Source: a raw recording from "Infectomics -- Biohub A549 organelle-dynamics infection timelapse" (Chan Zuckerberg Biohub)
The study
Live A549 human lung adenocarcinoma cells were imaged in 3D over time on Mantis, a combined label-free and light-sheet fluorescence microscope. With this marker, 81 fields were filmed in each of three conditions: uninfected (well B2), dengue virus at MOI 5 (B3) and Zika virus at MOI 5 (B4). Seeding density was 200000 cells.

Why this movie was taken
It is one field of the uninfected control (no virus or vehicle added), part of a collection made to compare cells and their organelles with and without infection; it was not chosen for what it shows and may be uneventful. Left: fluorescence, green = CAAX-mScarlet (plasma membrane), magenta = H2B-IFP (nucleus). Right: label-free phase of the same field, one plane. No channel reports infection. 0.260 µm per pixel; 11 frames, 120 min apart, from 5 h to 25 h after the other wells were infected (taking the archive's 'hours post perturbation' as the first frame). Fluorescence is a projection that may not span the cells' whole depth, shown with gamma 0.7 and fixed contrast; the brightest parts can saturate. Bleaching, drift and focus are uncorrected. Fields of one well can overlap, so they are not independent replicates.

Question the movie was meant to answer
How do the shape, position, number and appearance of uninfected cells and their nuclei change, if at all, over these 20 h, as a reference for the infected wells?

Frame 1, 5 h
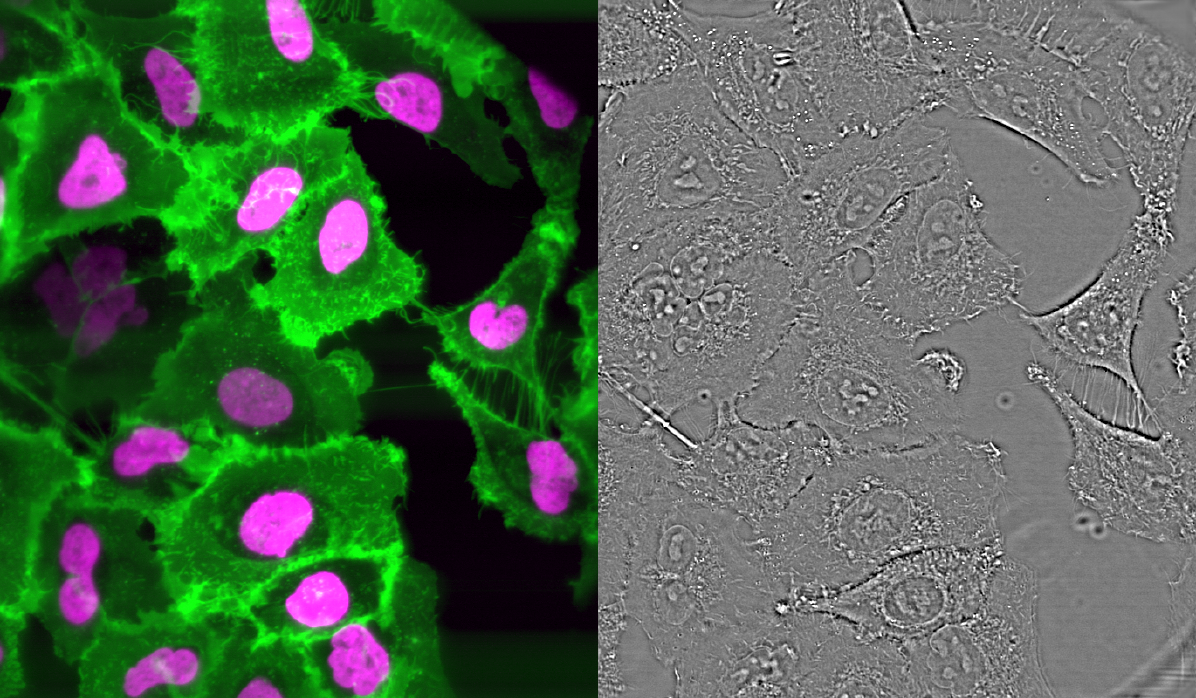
These A549 cells are epithelial-like lung carcinoma cells that spread on the substrate, crawl, touch and divide; in culture the line typically doubles in about a day, so 20 h should catch some divisions. CAAX-mScarlet is anchored to the inner face of the plasma membrane by a lipid tail, so it reports cell outline, surface folds and fine protrusions, while H2B-IFP sits in chromatin and reports nuclear shape and mitosis. With no virus added, the field asks how much change comes from ordinary growth and movement.

At 5 h the cells form a loose, well-spread sheet bordering bare substrate, with only fine tips touching across it. All clearly seen nuclei are in interphase, with diffuse H2B and nucleoli visible in phase, and none shows condensed chromosomes. Membrane marker is concentrated at spiky margins and contacts, and one cell pushes a thick ruffle into the gap, probably exploring it. Two neighbours across the gap are joined by many parallel membrane strands, probably retraction fibres or adhesive tethers left as they pulled apart.

The population is already uneven: reporter levels differ between cells, and several nuclei are notched or dumbbell-shaped. A dimly labelled group looks like one giant cell by its crowded nuclei, but faint membrane-marked borders run between them, making at least three cells. One of these has a nucleus partitioned into several lobes with separate nucleoli, or several small nuclei, suggesting an earlier division error. Such abnormalities therefore occur without infection.

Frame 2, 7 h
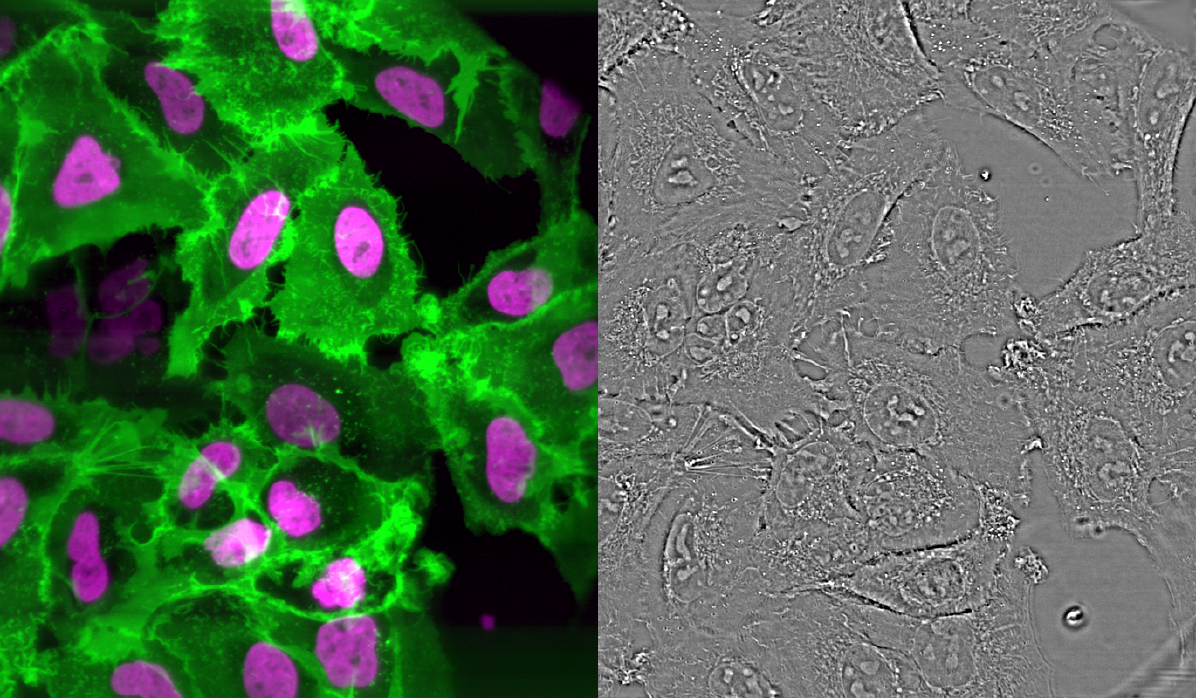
The sheet is closing its gap by crawling, and one cell has divided. Cells on the far side of the gap have advanced, and the fine contacts that spanned it have become a broader meeting with the facing sheet, splitting the bare substrate into two pockets. A neighbour has moved into the space once crossed by parallel membrane strands, which are gone. The central cell has lost its thick ruffle and spread a thin, flat lamella toward the new contact, as expected if ruffling gave way to stable, actin-driven spreading.

Where one large, bright nucleus sat in the lower sheet, two smaller nuclei of similar H2B brightness now lie about 17 µm apart with bright membrane between them. Mitosis, decondensation and partial respreading therefore fitted within two hours, and no condensed chromosomes were caught. Their H2B is streaky, and one nucleus has a frayed point reaching toward the other, as if the sister chromatin had not separated cleanly.

In the dim group, membrane-marked borders still separate three cells. Phase shows that one of them holds several sharply bounded nuclear compartments, each with a nucleolus, which fits either a deeply lobed nucleus or several small ones.

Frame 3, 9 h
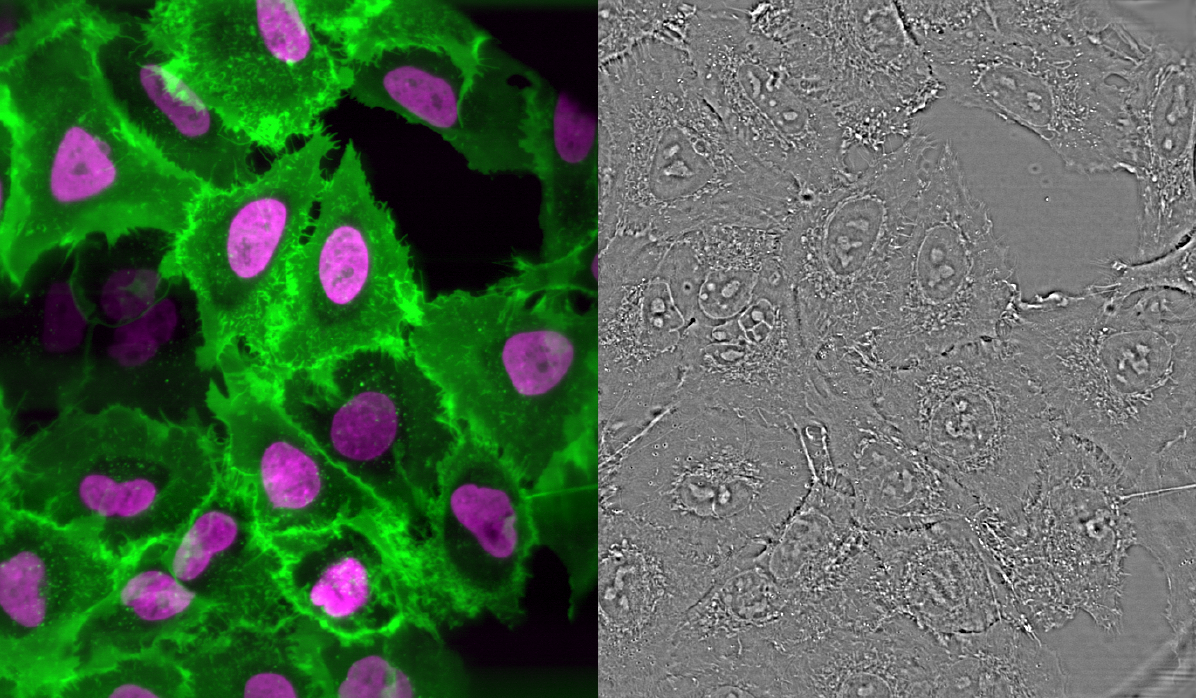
The cells are turning their first bridge across the gap into a continuous sheet, mainly by crawling and spreading. The weakly labelled central cell has moved toward the far side and now meets its neighbours along a broad membrane-marked border. The ruffles that crowded that meeting point are gone, replaced by a flat lamella, so the contact has probably damped protrusion there. Closure is not uniform: the lower pocket has shrunk, but the upper one remains open and has widened by about a fifth where a bordering cell shifted away.

In the crowded lower sheet, the daughters seen at 7 h have moved about 45 µm apart, and a neighbour's nucleus now lies near the line between them. They still appear incompletely separated: one nucleus extends short, faint H2B threads toward its sister, whose facing edge is drawn to a point. This suggests a chromatin bridge, although no continuous thread is resolved.

A dumbbell-shaped nucleus there appears to have turned by about a quarter, and one near the lower gap has changed from oblong to indented, probably under cytoskeletal forces as the cells reshaped. No mitotic figures are visible. The nuclei of the dim cells shift position but stay on their own sides of the membrane borders.

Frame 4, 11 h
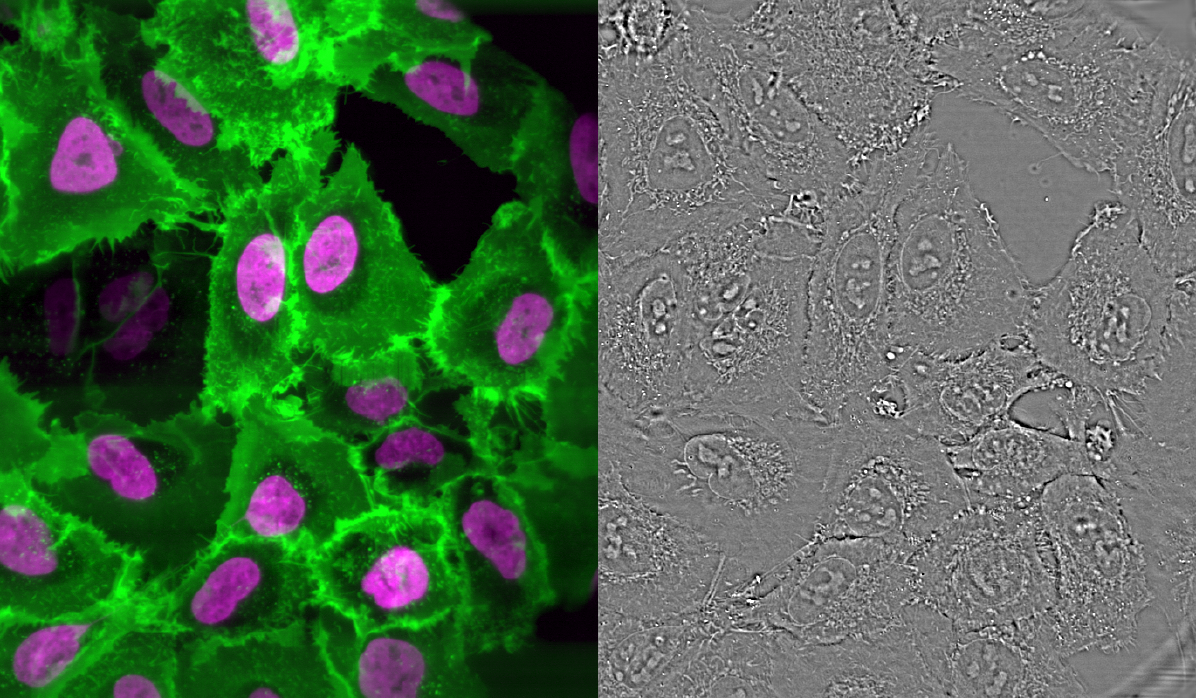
One cell in the middle of the sheet has almost certainly divided, while an earlier division is shown to be incomplete. At 9 h the mid-sheet cell held a single large, round, weakly H2B-labelled nucleus; now two smaller nuclei of matching dimness lie side by side in its place, with a membrane-marked border between them. Each carries about half the total H2B signal, and both are already decondensed, so mitosis and nuclear re-formation fell between frames. The daughters remain small, with high-contrast edges in phase and a small opening beside them. Probably the mother pulled in its margins to round up, and the daughters have not yet respread over its whole footprint.

Lower in the sheet, a thin H2B-positive thread about 45 µm long now runs unbroken between the two daughters first seen at 7 h, and both nuclei taper toward it. This is a chromatin bridge: the sisters are crawling apart with their chromatin still joined.

The cell to the right of the new daughters has drawn into a compact shape and pushed up along the upper gap, narrowing it while keeping contact with the central cell. The dumbbell-shaped nucleus near the dim cells is now a smoother oval, which favours mechanical deformation over fixed damage.

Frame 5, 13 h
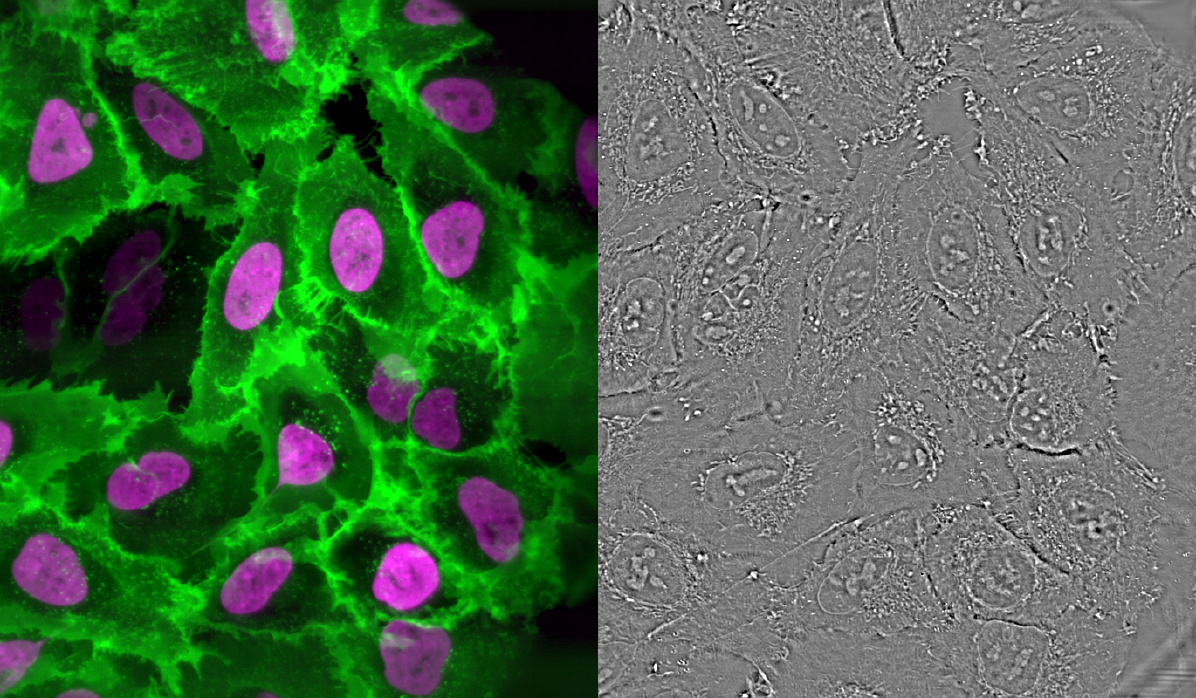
The sheet has nearly sealed its upper gap, mostly because one cell migrated in. The compact cell on the gap's right flank crawled up and inward by about a nuclear length or more, and its membrane now runs along the central cell and the far sheet. Only a small pocket remains, edged by fine membrane protrusions that probably probe for contact. Its nucleus changed from oblong and waisted to broad with a shallow notch, so nuclear shape again shifts as the cell spreads.

The two mid-sheet daughters stay side by side with a membrane-marked border between them, and the opening beside them has closed, consistent with respreading after division. A neighbour's membrane probably overlaps one daughter's nucleus.

The older sisters have crawled farther apart, stretching their chromatin bridge to about 75 µm; it thins and fades in the middle, and both nuclei are pulled to a point where it leaves them.

Below the dim cells, an oval nucleus is now two-lobed, with membrane signal crossing its waist. Phase still suggests one outline, favouring a deep fold over division. Of two small H2B bodies lying against the upper-left nucleus since 5 h, the larger now stands clear of it, probably a micronucleus. No mitotic figures are visible.

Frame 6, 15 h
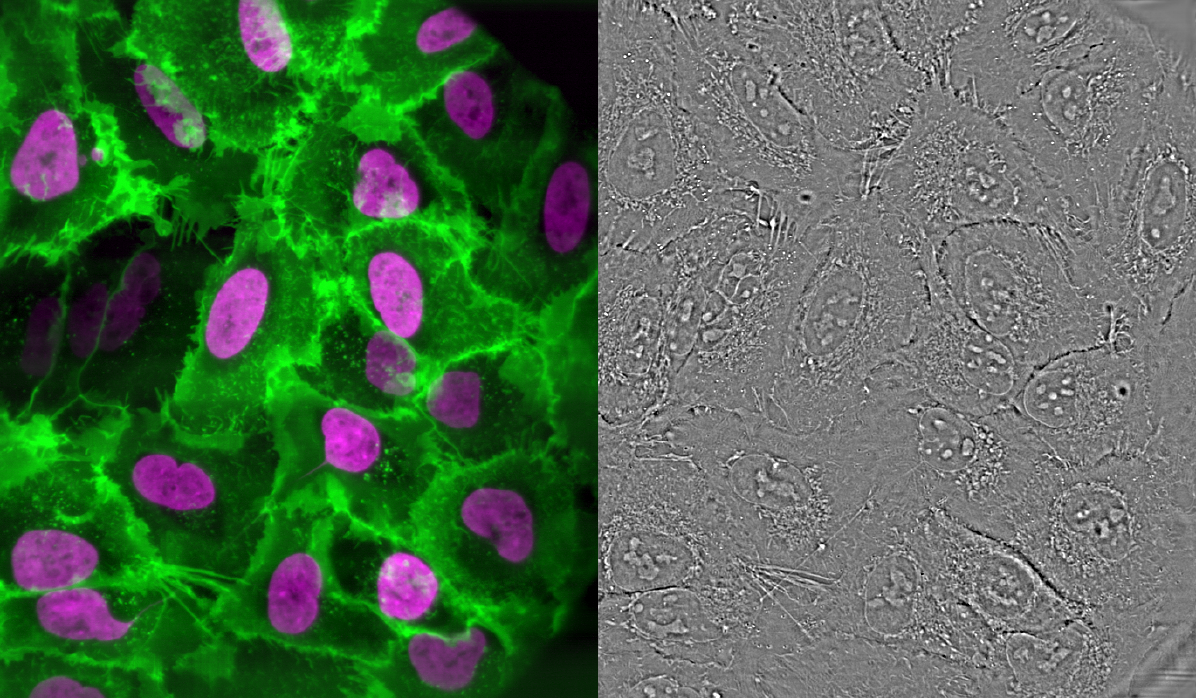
The cells have closed the upper gap, and the sheet now keeps rearranging from within. The right-flank cell, best matched by its notched nucleus, has apparently moved about one nuclear length into the former gap. The neighbour with the smooth oval nucleus has shifted back beneath it, so the two cells probably slid past each other while remodelling their shared border. Spiky membrane at the new junctions suggests that contacts are still maturing.

The mid-sheet daughters' nuclei have moved farther apart, with bright membrane between them, consistent with respreading as separate cells.

Just below them, the upper of the older sisters still has chromatin drawn from its tip toward the lower sister, whose nucleus is pulled into a curved beak. The bridge spans about 65 µm and no longer runs straight, and its middle is barely above background, so it has thinned or lies partly outside the imaged depth.

Below the dim cells, the two-lobed nucleus has a shallower waist, supporting a fold over division. The larger H2B body beside the upper-left nucleus stays clear of it, favouring a micronucleus, while the smaller remains against the nuclear edge. No mitotic figures are visible.

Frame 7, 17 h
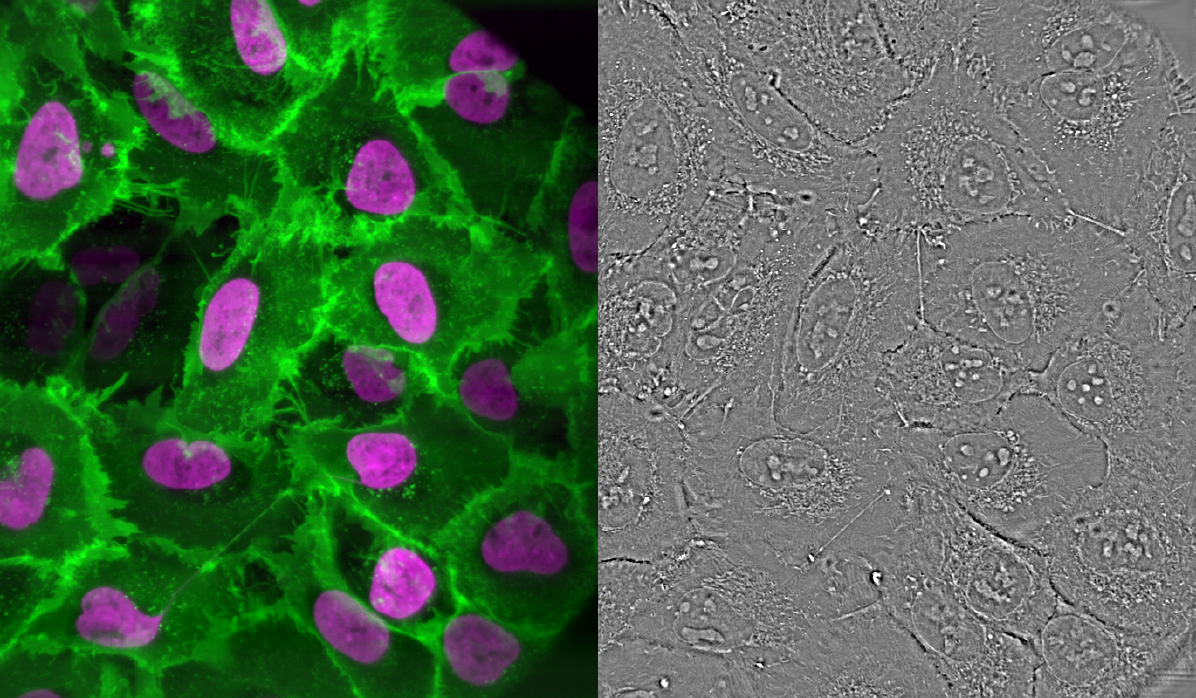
The cells are still sliding past one another in the closed sheet, and the chromatin bridge between the older sisters is now plainly visible as a straight, taut thread. It leaves the beak-shaped lower nucleus, crosses the sheet and bends sharply before meeting the nucleus below the mid-sheet daughters, spanning about 60 µm. A few micrometres at the bend are very faint, so the bridge may be thinnest or already failing there. The upper nucleus no longer tapers to a point; its thread now leaves along the nuclear edge, so the pull on it has probably changed direction. The bridge has lasted at least 10 h since the division.

Among the weakly labelled cells, one nucleus now lies crosswise, while membrane-marked borders still separate it from its neighbours, so each cell's nucleus is turning on its own, probably carried by cytoskeletal forces.

The cell in the former upper gap has a rounder nucleus, and the folded one below the dim cells is now an oval with a shallow notch, again showing reversible deformation. The mid-sheet daughters' nuclei are farther apart. Both small H2B bodies now stand clear of the upper-left nucleus, both probably micronuclei. No mitotic figures are visible.

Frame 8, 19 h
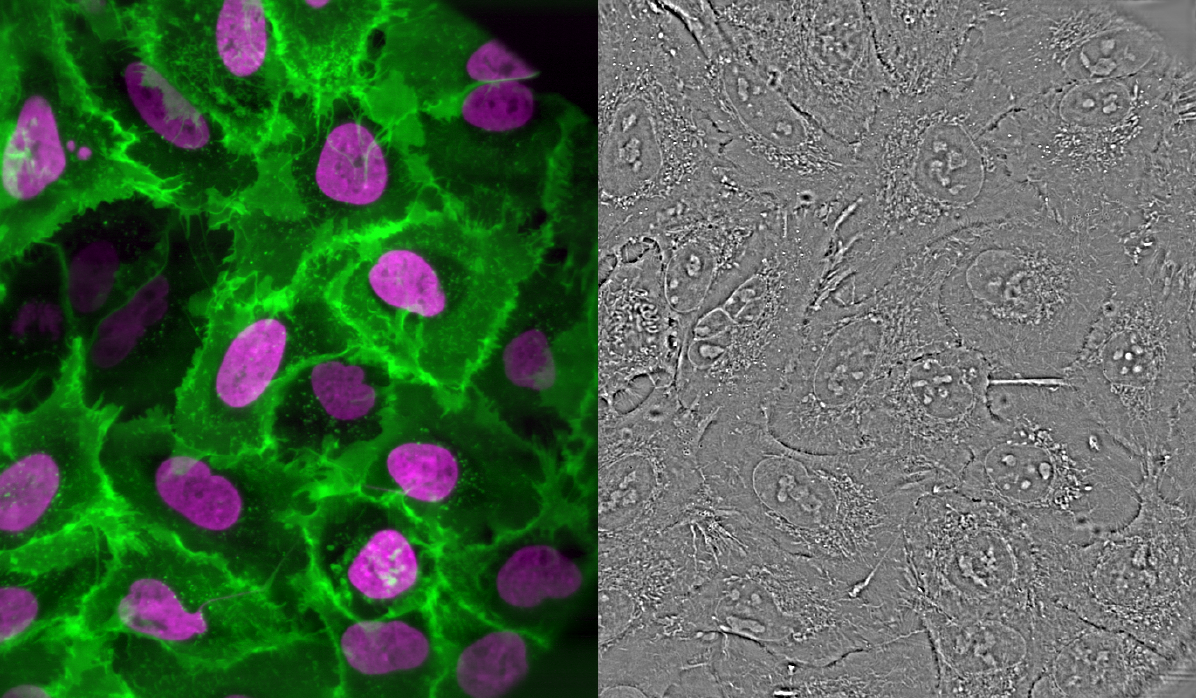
One weakly labelled cell is in mitosis. Its H2B has condensed into an arched row of thick, short rods, and where phase showed a nuclear outline with nucleoli there is now a coarse, granular body with a sharp, scalloped margin and fibres beside it. Prometaphase or early metaphase fits best; early death would more likely give rounded, scattered clumps. Its membrane-bordered neighbours stay in interphase, including the one with the partitioned nucleus, as expected of separate cells on separate cycles.

The chromatin bridge across the lower sheet is no longer taut. A long H2B arm still leaves the beak-shaped nucleus but is sharply kinked, and a shorter curved arm leaves the nucleus below the mid-sheet daughters; about 14 µm between their tips shows little or no signal. The bridge has therefore slackened and may have broken, with both ends still attached to chromatin, though a very thin middle could escape detection.

The mid-sheet daughters' nuclei have moved well apart as they migrate separately. The folded nucleus has turned diagonally, keeping its shallow notch.

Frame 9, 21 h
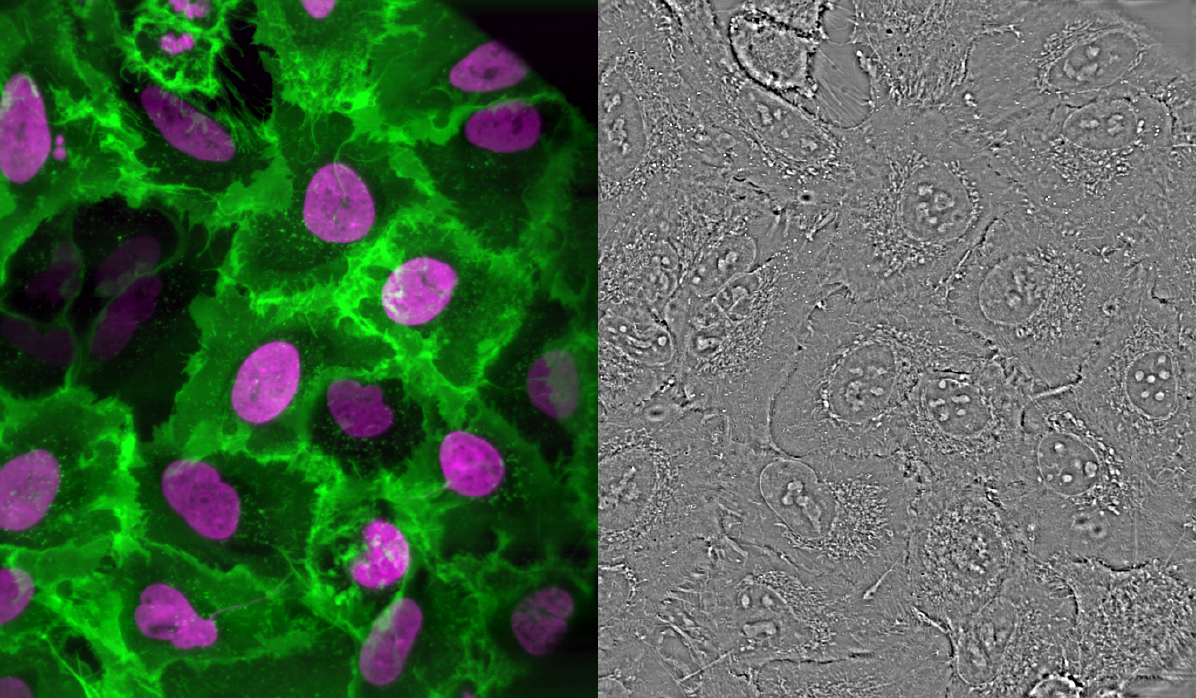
The closed sheet is still proliferating, with two divisions now visible and probably a third. At the upper edge, the cell whose large oval nucleus was in interphase at 19 h has apparently rounded up. Its chromatin is now two small, compact H2B masses with a membrane-marked border between them, its surface is crowded with membrane folds, and phase shows a sharp margin. Parallel retraction fibres cross the bare patch it vacated, probably keeping it anchored while it divides. Telophase with cytokinesis under way fits best, though the field edge cuts off one mass.

The weakly labelled cell that was in mitosis at 19 h is replaced by two nuclei with nucleoli and a new membrane-marked border between them, making four nuclei where three were clear. At the lower edge, a rounded, sharp-edged cell with a scrap of bright H2B is mostly out of view; it is probably dividing too.

The chromatin bridge is now clearly broken: both sisters keep an H2B arm, and their tips are about 33 µm apart. The upper-right nuclei, touching at 19 h, have moved apart.

